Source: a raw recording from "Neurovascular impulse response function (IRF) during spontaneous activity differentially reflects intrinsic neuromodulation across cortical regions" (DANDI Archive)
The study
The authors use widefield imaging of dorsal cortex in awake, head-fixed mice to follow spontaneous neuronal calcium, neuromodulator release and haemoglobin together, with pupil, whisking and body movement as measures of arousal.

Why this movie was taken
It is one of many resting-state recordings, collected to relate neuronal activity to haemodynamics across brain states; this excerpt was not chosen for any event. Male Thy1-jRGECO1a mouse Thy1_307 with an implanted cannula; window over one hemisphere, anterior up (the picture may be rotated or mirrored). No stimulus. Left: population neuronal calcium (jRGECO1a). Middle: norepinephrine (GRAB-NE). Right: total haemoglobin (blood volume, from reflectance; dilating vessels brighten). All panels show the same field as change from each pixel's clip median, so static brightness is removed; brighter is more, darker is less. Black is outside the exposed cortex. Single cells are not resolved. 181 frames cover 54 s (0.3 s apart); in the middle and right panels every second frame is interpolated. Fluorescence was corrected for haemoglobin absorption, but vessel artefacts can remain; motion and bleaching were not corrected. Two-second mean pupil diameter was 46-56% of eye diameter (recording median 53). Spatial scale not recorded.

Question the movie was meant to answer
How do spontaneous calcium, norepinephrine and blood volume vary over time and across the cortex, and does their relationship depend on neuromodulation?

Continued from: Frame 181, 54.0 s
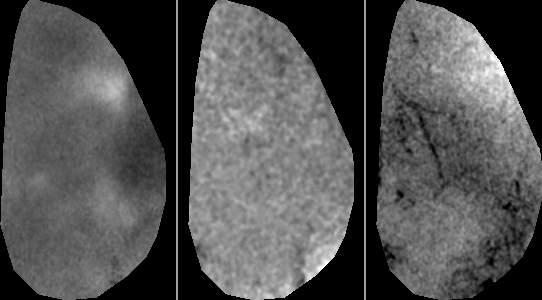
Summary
Cortical neurons, noradrenergic axons and blood vessels form a coupled system: local firing can dilate arterioles, while norepinephrine can constrict them. Over 54 s, neurons alternated between brief regional bursts and quiet, with broader bursts at 6.6, 24.9, 30.6 and 38.1 s. The posterior territory, probably visual cortex, repeatedly fell silent (8.4, 12.3, 21.6, 31.8, 40.8 s).

Arterioles filled and emptied every few seconds, often almost cortex-wide, with peaks near 4.8, 10.2, 14.4, 17.4, 20.4, 23.4, 30.0, 37.8, 42.0 and 51.0 s. Constriction often began in the outer anterior trunk and reached other arterioles later (15.0-16.2, 38.4-40.2, 42.6-43.8, 46.2-49.5 s), but not at 24.6 or 26.4 s. Long smooth vessels, probably veins, sometimes filled and emptied late.

Arousal also changed. From 21.6 to 31.8 s GRAB-NE averaged about 1% above the rest of the clip; the pupil widened from 47% of eye diameter (12-16 s) to 56% (24-26 s). Blood volume stayed at or below median from 24.6 to 28.8 s. In other work noradrenergic axons track arousal [PMC10238096].

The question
The movie answers this partly, and the answer depends on scale. Locally, once the cortex-wide average is removed, blood volume follows calcium by about 0.6-1.2 s with modest strength (correlation about 0.3), as at the outer mid-cortical margin at 21.9-22.8 s. Cortex-wide, a calcium rise is instead followed about 1.8 s later by higher GRAB-NE (0.57) and less blood (-0.49). In two other clips of this mouse cortex-wide blood volume followed calcium positively (about 0.6 at 0.6-1.2 s), so coupling varies between recordings. Noradrenergic constriction could explain the reversal, but so could a shared rhythm.

GRAB-NE does mirror blood volume (-0.5), but does not lead it: several constrictions began before it rose, and refilling began while it was high (29.4, 53.4 s). The mirroring is weak in central cortex and strongest in the anterior double ring, probably lamp glare with failed haemoglobin correction. The slow rise at 21.6-31.8 s appears everywhere and is more convincing. Whether norepinephrine causes the change needs receptor block or manipulation.

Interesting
First, constriction often starts at an arteriole's marginal end and proceeds tree by tree; the outer trunk tends to lead central arterioles by up to 0.6 s. This could reflect conducted vasomotor signals or upstream pressure changes. I am fairly confident of the pattern, but not the mechanism. Faster imaging of diameter and flow, with endothelial conduction or sympathetic input blocked, would test it.

Second, the posterior territory falls silent as a unit, with an active rim at 12.3 s, and local blood volume is lowest about a second later at 9.0 and 32.4 s. Thalamic withdrawal or local inhibition could cause the silence. The silence is convincing; its identity and cause are guesses. Retinotopic mapping, thalamic recordings and interneuron silencing would help.

Third, blood volume cycles mostly every 3-5 s, near or just above the upper end of the 0.05-0.25 Hz vasomotion band described in awake mice [PMC12361817]. This could be vasomotion paced by neuronal bursts, or an intrinsic vascular rhythm. I am moderately sure of the cycling, but aliased breathing or movement could contribute at 0.6 s haemoglobin sampling. Faster imaging with respiration and blood pressure recording, then local neuronal silencing, would separate these.

